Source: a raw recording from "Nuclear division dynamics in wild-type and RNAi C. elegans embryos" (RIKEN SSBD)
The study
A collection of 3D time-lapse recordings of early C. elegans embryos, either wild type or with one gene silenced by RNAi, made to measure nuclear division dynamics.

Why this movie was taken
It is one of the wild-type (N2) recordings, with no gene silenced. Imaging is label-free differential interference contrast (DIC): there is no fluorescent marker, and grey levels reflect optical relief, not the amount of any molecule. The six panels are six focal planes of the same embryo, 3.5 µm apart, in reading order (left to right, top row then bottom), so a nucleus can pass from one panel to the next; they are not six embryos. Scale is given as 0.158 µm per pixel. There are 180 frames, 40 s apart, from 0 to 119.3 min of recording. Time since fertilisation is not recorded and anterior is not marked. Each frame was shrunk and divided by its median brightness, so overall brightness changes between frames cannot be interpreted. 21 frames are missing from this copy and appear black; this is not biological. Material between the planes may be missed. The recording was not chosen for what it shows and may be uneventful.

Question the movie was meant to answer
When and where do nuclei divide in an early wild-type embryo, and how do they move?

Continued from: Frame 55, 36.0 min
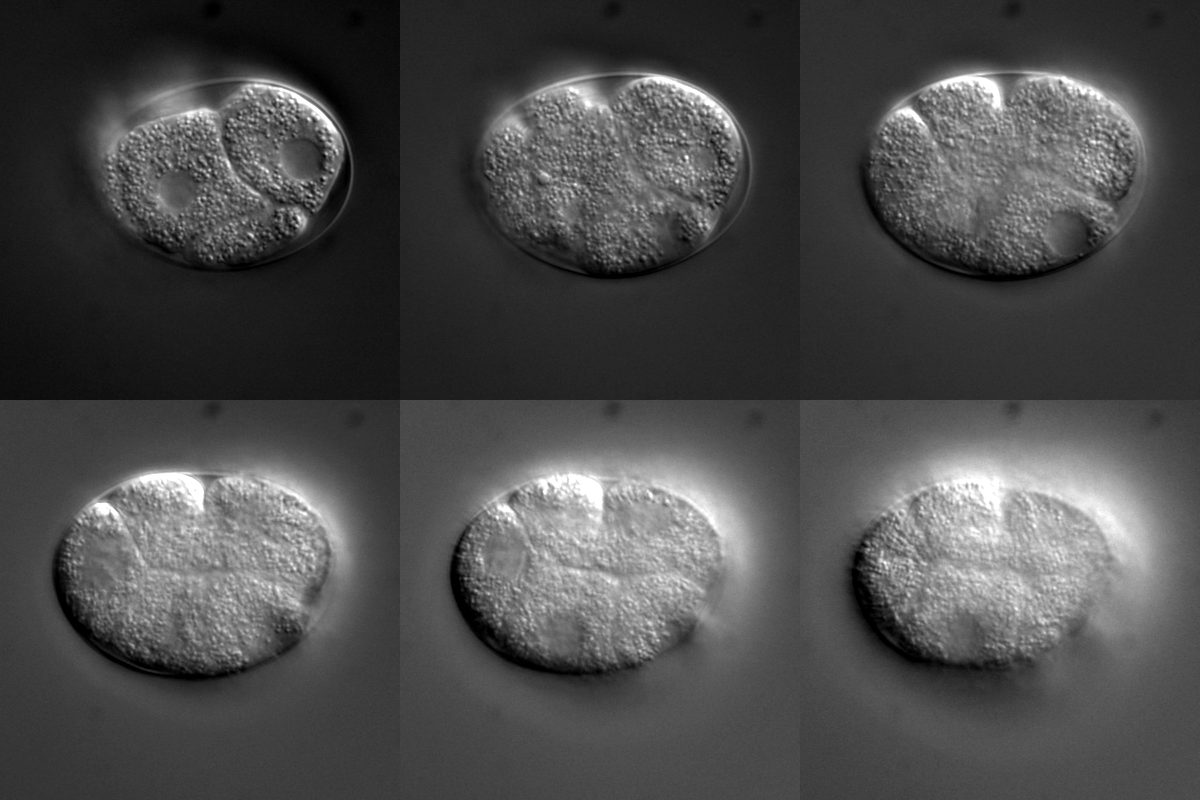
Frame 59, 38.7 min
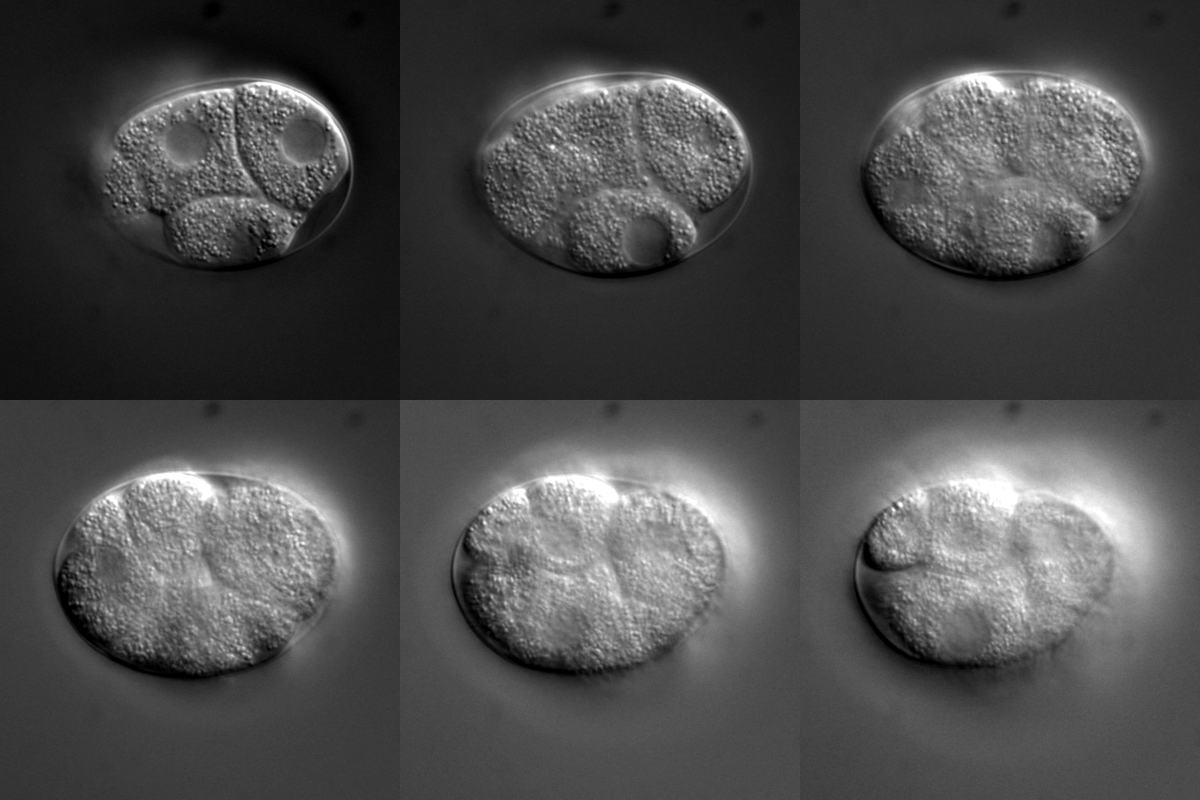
The embryo is rolling about its long axis while completing EMS division, and P2 is probably now cleaving too. The roll is fastest from 37.3 min: dorsal ABar spreads into the top plane as its nucleus rises from the third plane to the second, and ABpl's nucleus shifts ventrally. The MS–E notch disappears from the upper planes, and MS extends dorsally in the deep ones. These opposite movements suggest rotation within the eggshell, dorsal side toward the viewer, though active cell rearrangement may contribute. Eggshell compression and the chiral cortical flows known from AB divisions are possible drivers, but neither is reported here.

MS and E now meet along a longer border, and E shows a faint nuclear disc, consistent with telophase. P2's clear region becomes diffuse across several planes; then, between 38.0 and 38.7 min, a deep indentation isolates a small rounded cell posteriorly beside E. This may be P3 separating from C, although the roll could instead have exposed a P2–ABpr cleft. ABal and ABpl keep crisp interphase nuclei.

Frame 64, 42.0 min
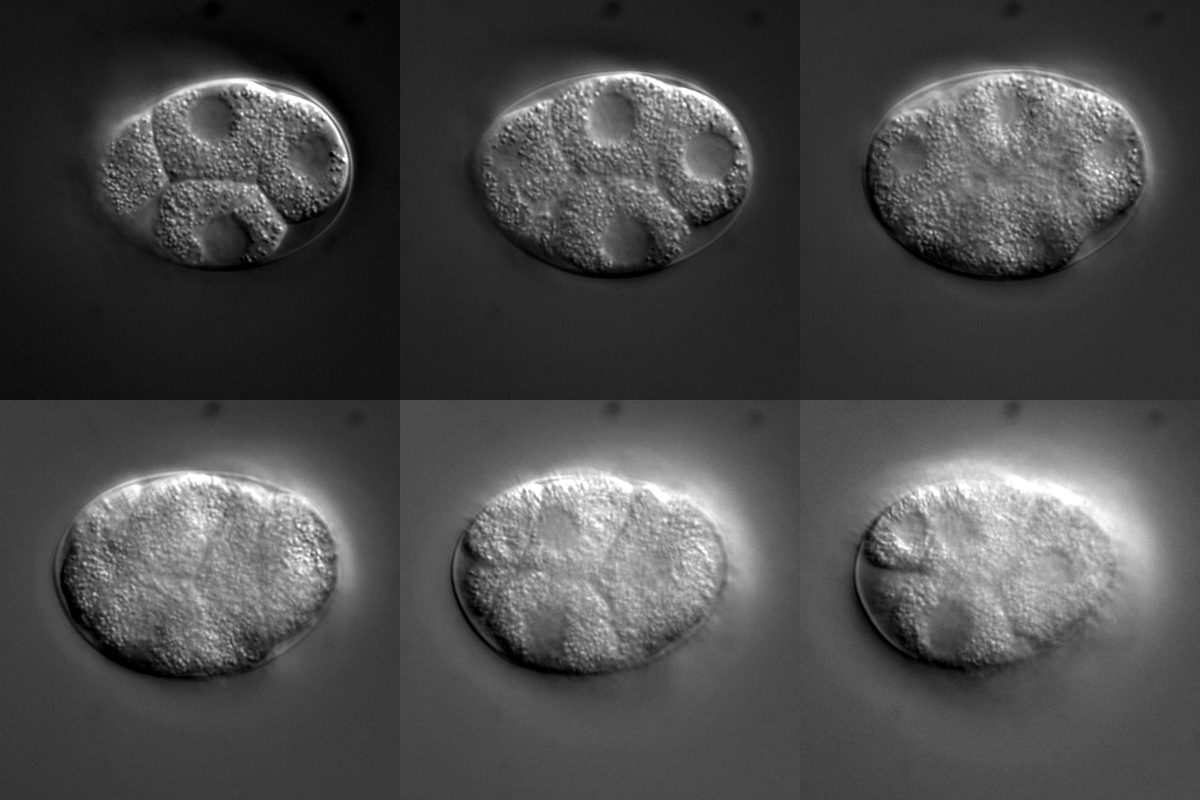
P2's division is now well supported: provisional C lies posteriorly in the upper planes and smaller P3 lies deep, so the embryo has probably reached eight cells. C's convex border with ABpl sharpens by 40.0 min. A nuclear disc then clears in C, plainest in the third plane from 41.3 min, and another appears in P3 in the sixth, consistent with telophase and nuclear rebuilding. The earlier indentation is probably the P3–ABpr cleft, rather than the C–P3 furrow itself; it closes to a straight contact as P3 flattens, probably through adhesion and falling cortical tension.

The roll continues gradually. ABar's nucleus rises into the top plane, while ABpl's and ABal's sink into the second. ABpl also slides anteriorly and ventrally, pushing its border into ABal's territory, so cells are rearranging as well as rotating together. E and MS show clearer deep nuclei, and the AB nuclei stay crisp, with no sign of their next mitosis.

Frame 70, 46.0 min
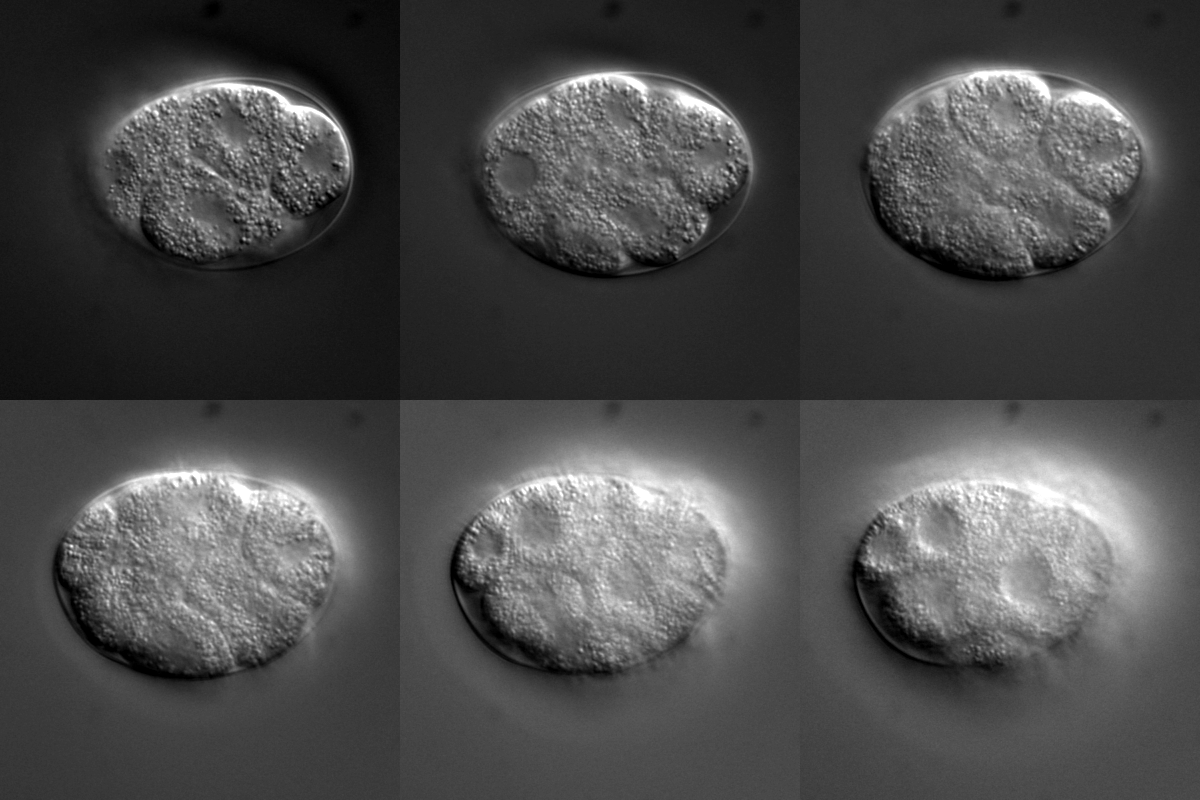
The four AB granddaughters are going through their next mitosis nearly together, taking the embryo from eight cells toward twelve, while the other lineages stay in interphase. ABar's nuclear edge softens first, by about 43.3 min, and ABpl's and ABal's become diffuse by 44.7–45.3 min, consistent with envelope breakdown. The shape change is then fast: between 45.3 and 46.0 min several clefts open in the upper three planes, separating rounded cells at the anterior end and along both flanks of the embryo, which now lies with its dorsal side largely toward the viewer. Clear areas in several of these cells are probably spindle poles or re-forming nuclei. These clefts support anaphase and cytokinesis, but some may be gaps between mitotically rounded neighbours, so not every sister pair can be assigned. ABpr's deep nucleus also fades, though its furrow is unresolved.

E and MS keep distinct nuclei in the deep planes, as does C in the second plane and P3 in the fifth. This division order fits the faster AB cycle seen in other embryos.

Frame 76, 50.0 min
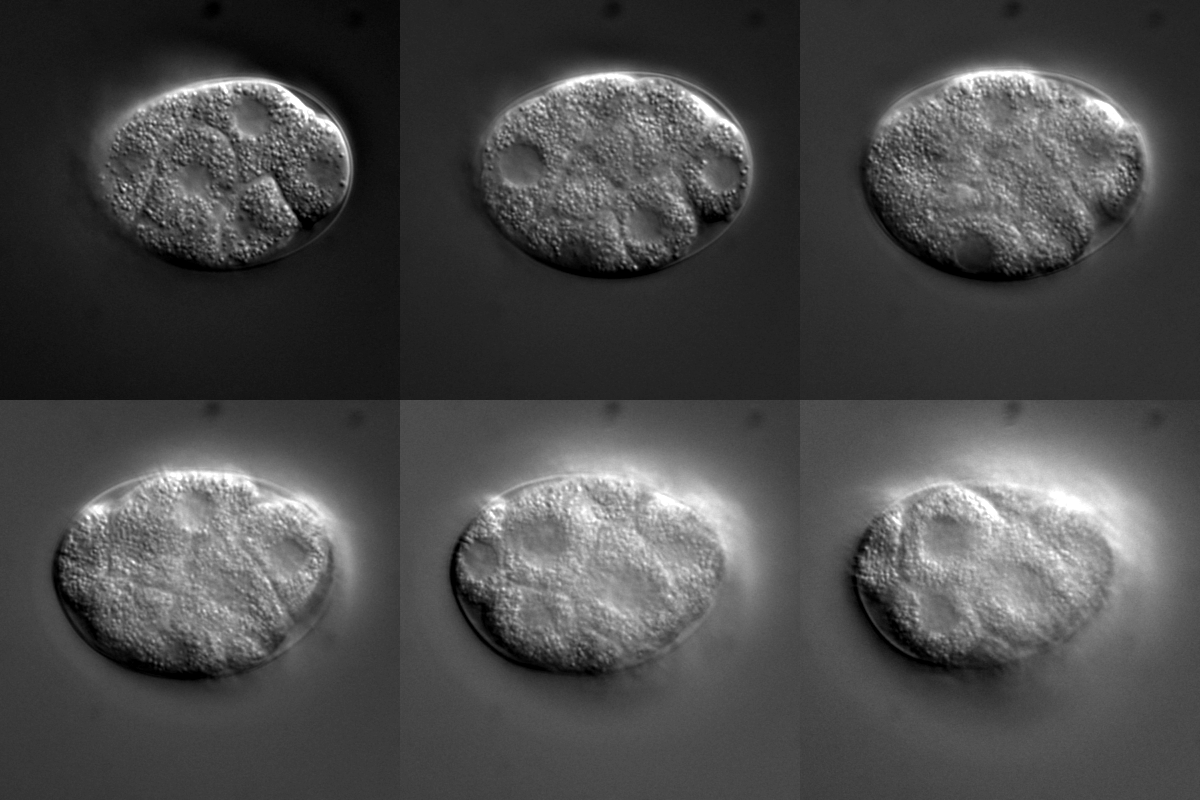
The AB lineage has completed its division and its daughters are rebuilding nuclei, so the embryo has probably reached twelve cells. Smooth nuclear discs clear in a dorsal cell of the upper planes by 48.0 min. By 50.0 min they also mark anterior and flank AB cells at several depths, although not all eight can be counted. This confirms the anaphase inferred earlier, but individual sister pairs remain uncertain.

The cells then repack. Rounded bulges flatten into straighter contacts and the notch on the provisional anterior-left flank becomes shallower, probably as mitotic cortical tension falls and adhesion spreads. A second anterior cleft persists on the opposite flank, the side that was dorsal before the roll, beside a wedge-shaped cell.

Deep inside, MS and E are probably approaching mitosis next. MS's nuclear edge softens into a diffuse clear area, while E rounds up with a convex border by 50.0 min, fastest in the last 40 s; a depth shift could contribute. C and P3 retain nuclei, and C's is crisp, fitting the usual order in which they divide later.

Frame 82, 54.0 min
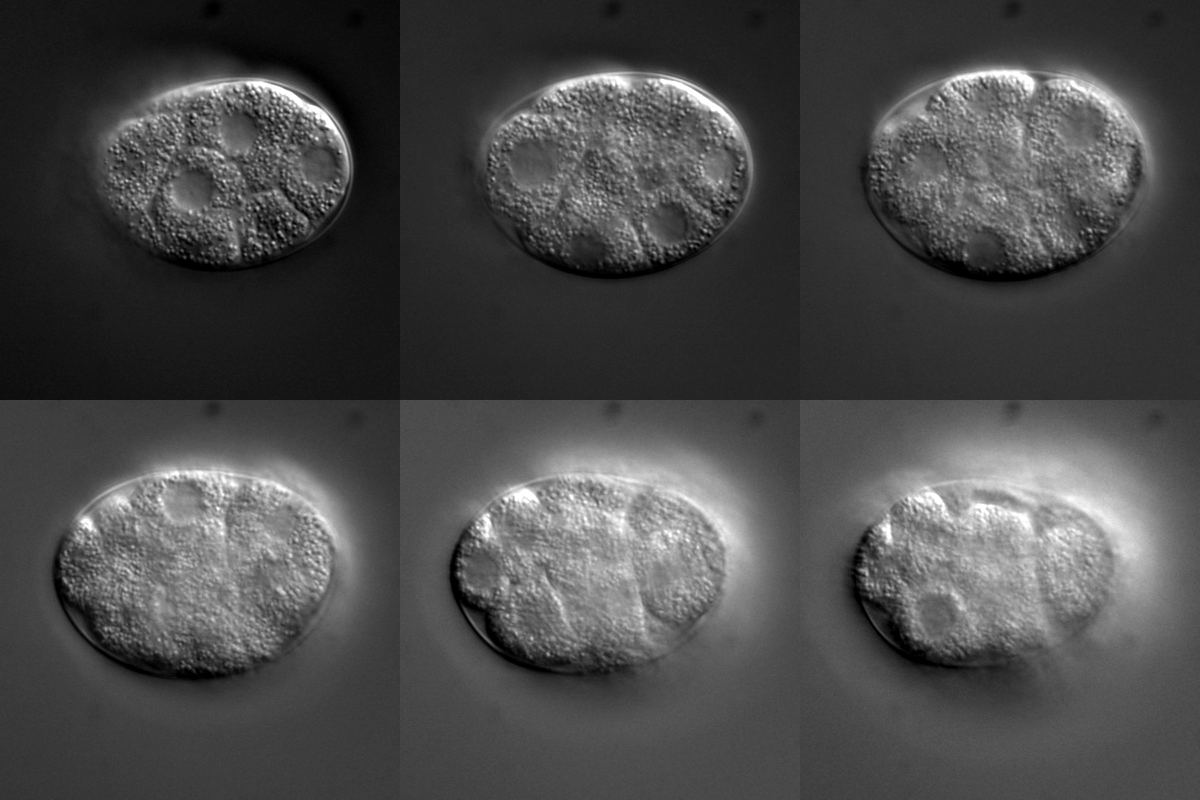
MS and E are now dividing in the deep planes, while the AB daughters, C and P3 stay in interphase. E's nuclear disc softens through 51.3 min and is gone by 52.0 min, supporting the approaching mitosis inferred earlier. MS, stretched obliquely forward from E, has a clear area near its anterior end by 52.7 min. A sharp transverse border then cuts the fourth to sixth planes by 53.3 min, leaving a rounded cell at the anterior end; this is probably MS's furrow separating MSa from MSp, continued in the deepest plane by the contact with E. E meanwhile broadens along the long axis, and from 53.3 min a notch cuts into its posterior half, deepening by 54.0 min; this is probably its own cytokinetic furrow. Complete separation cannot yet be confirmed. MS and E thus cleave within about a minute of each other and some 8 min after the AB cells, the order known from other embryos.

The AB nuclei become larger and crisper, and the anterior cleft on the former dorsal side closes as these cells flatten together. C and P3 retain nuclei, as expected for their longer cycles.

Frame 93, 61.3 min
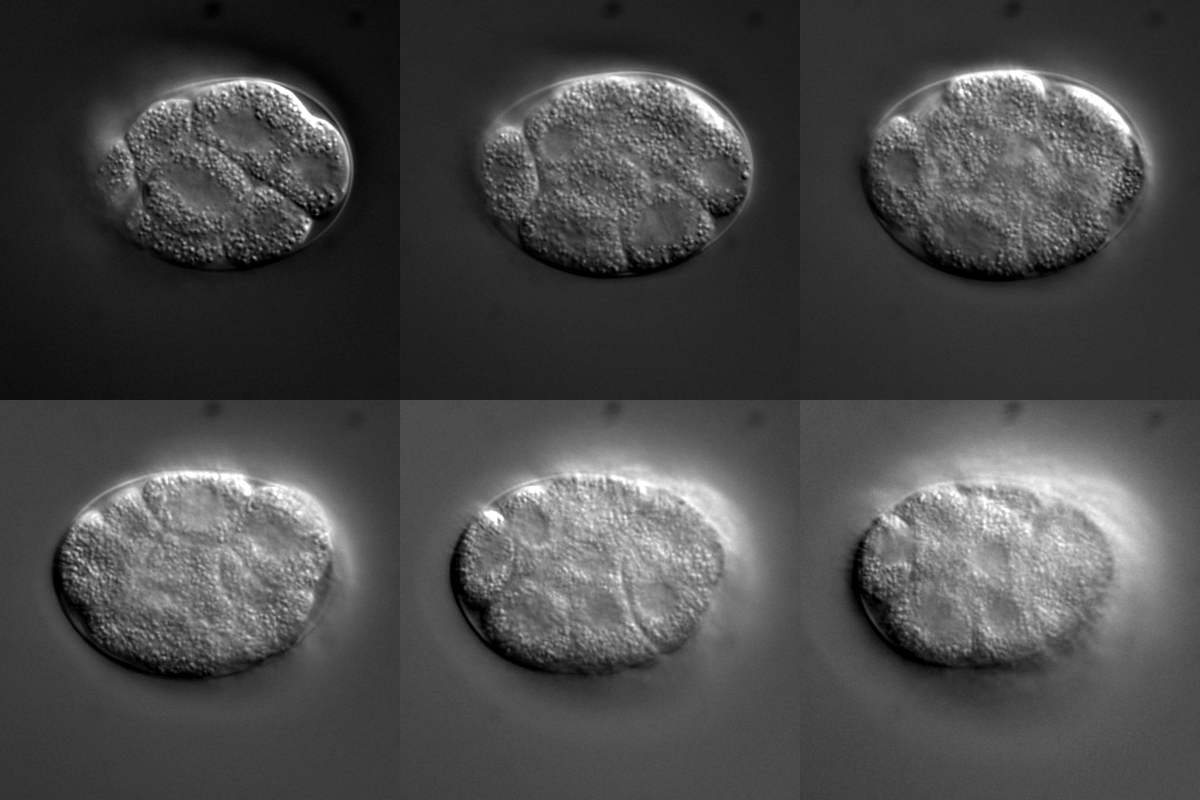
E and MS finish dividing, C divides into provisional anterior (Ca) and posterior (Cp) daughters, and the AB descendants begin their next round. E's furrow crosses the cell by 54.7 min, and small nuclear discs mark separate cells in the fifth and sixth planes from about 56.7 min, supporting completed E and MS divisions, though sisters cannot all be paired. C's crisp nucleus, present in the second plane at 54.0 min, is a diffuse clear area by 56.7 min. A notch follows at 57.3 min, and by 58.7 min a steep border isolates a rounded posterior cell in the upper planes. Nuclear areas on both sides by 61.3 min support division rather than simple displacement.

The embryo has probably reached fifteen cells. A disc in provisional P3 remains, without a visible furrow.

The upper AB nuclei stay crisp until 58.7 min, then become broad and soft-edged by 60.0–61.3 min as clefts open between rounding cells. This suggests nearly synchronous envelope breakdown and rising cortical tension, about 15 minutes after their last division; no AB cytokinesis is yet certain.

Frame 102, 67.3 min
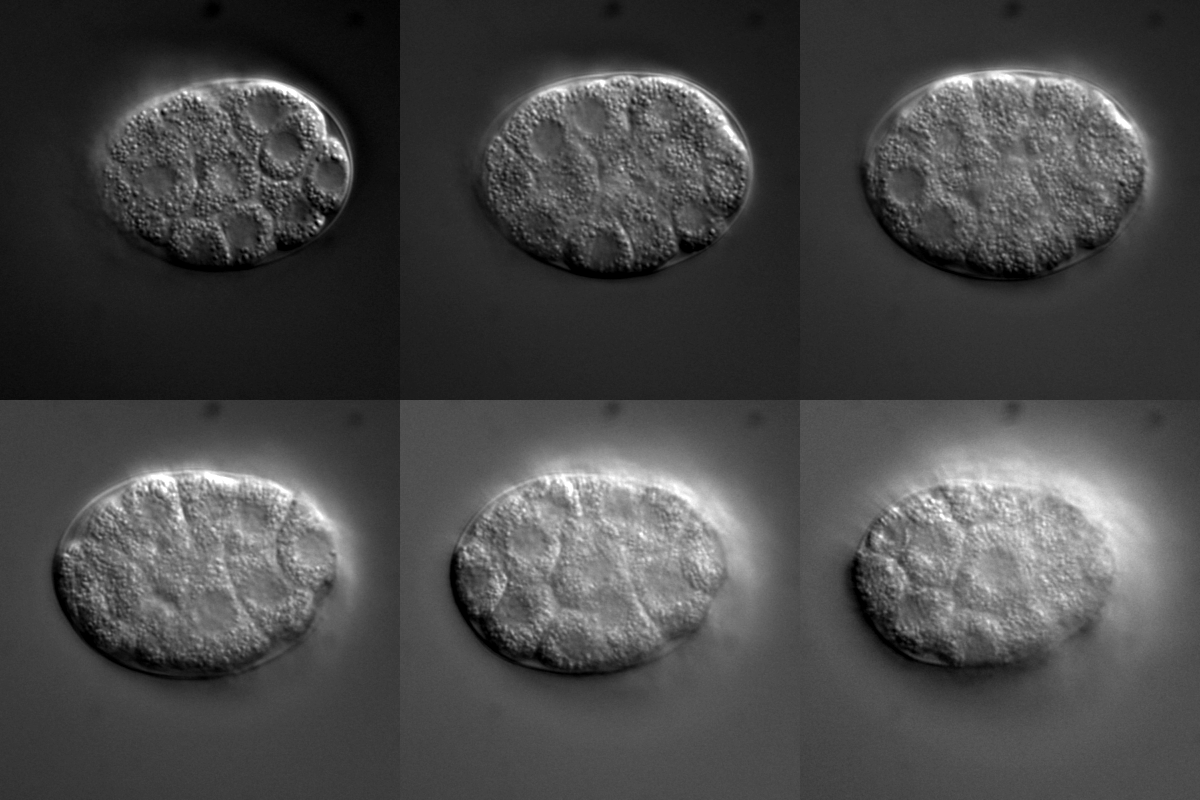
The AB lineage has completed its next nearly synchronous division, confirming the mitosis inferred at 61.3 min, and is rebuilding nuclei in smaller daughters. AB cells in the upper planes stretch and their broad clear areas vanish by 62.6 min, consistent with anaphase. New boundaries and small paired nuclei follow by 64.0 min, and these become crisp discs by 67.3 min. Sixteen AB cells and about 23 in total are expected, but I cannot count them all. With little growth between divisions, cells shrink each round, so crowding increases.

The posterior C daughter flattens against its neighbours, closing its cleft, while crisp nuclei persist nearby, supporting the earlier C division. Falling cortical tension and adhesion probably drive this repacking.

Several small rounded cells become distinct at the deep posterior end between 65.3 and 67.3 min. P3 may have divided into D and P4, which usually follows this AB round, but no furrow can be assigned confidently. Large interphase nuclei remain in central deep cells, probably E or MS daughters.

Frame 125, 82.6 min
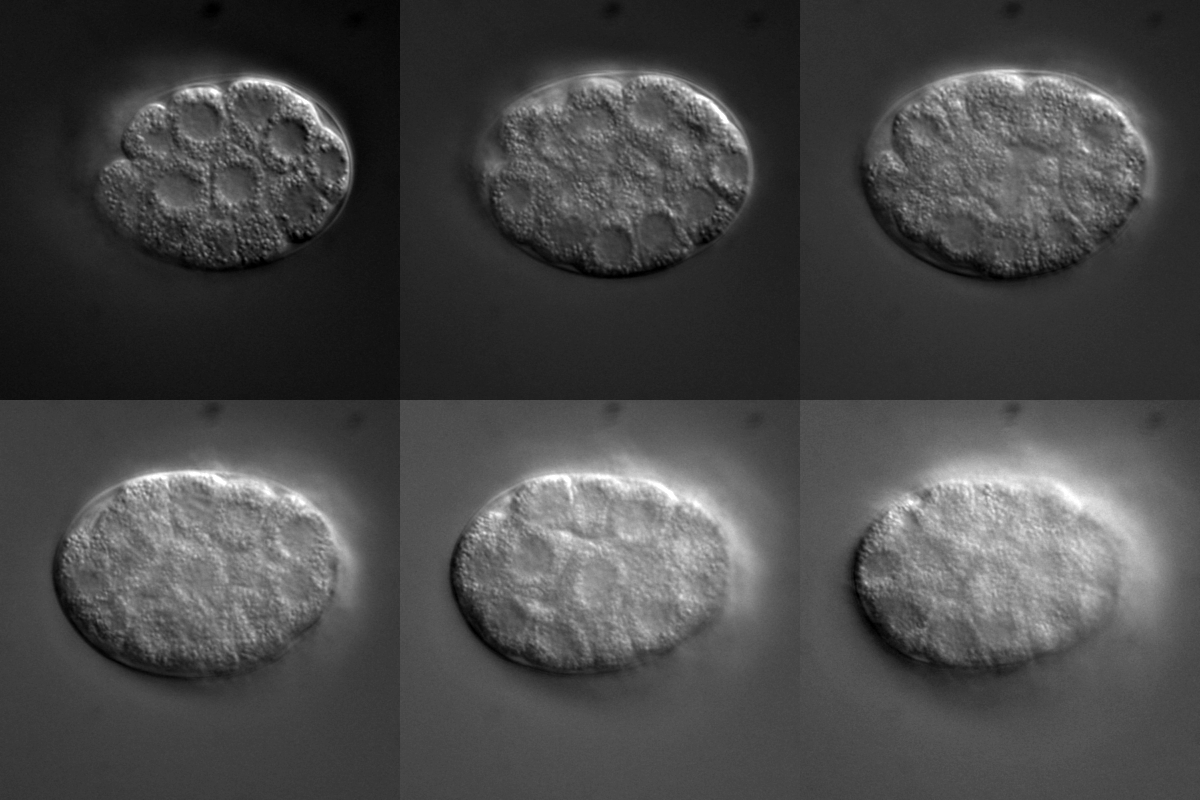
The two E daughters are probably moving inward, beginning gastrulation, while the AB descendants remain in interphase. A large central nucleus lies in the deepest plane until about 74 min, then is sharpest in the fifth, one 3.5 µm plane further in, from about 75 min; a second large nucleus just posterior to it makes the same move by 73–75 min. Both persist undivided, and a surface AB nucleus stays in the top plane throughout, so a focus shift is a poor explanation. Their size, central and initially ventral position and long interphase identify them as Ea and Ep with fair confidence. In other embryos these cells internalise first, at the 26-cell stage, aided by apical myosin and by neighbours that spread over them (PMC3583717).

Other deep nuclei, anterior to and beside the central one, disappear around 72–74 min as new borders appear by 74.6 min, consistent with MSa and MSp dividing about 20 min after their birth. At the posterior end, a crisp nucleus softens by 80.0 min, and clefts deepen around rounded cells by 82.6 min, perhaps a C daughter dividing.

In the upper planes, AB nuclei enlarge by 72.6 min and several stay crisp at 82.6 min, nearly 20 minutes after their last anaphase, so their cycle is lengthening from the earlier 14–17 minutes. AB nuclei along one margin sink from the first plane into the second, consistent with slight local repacking.

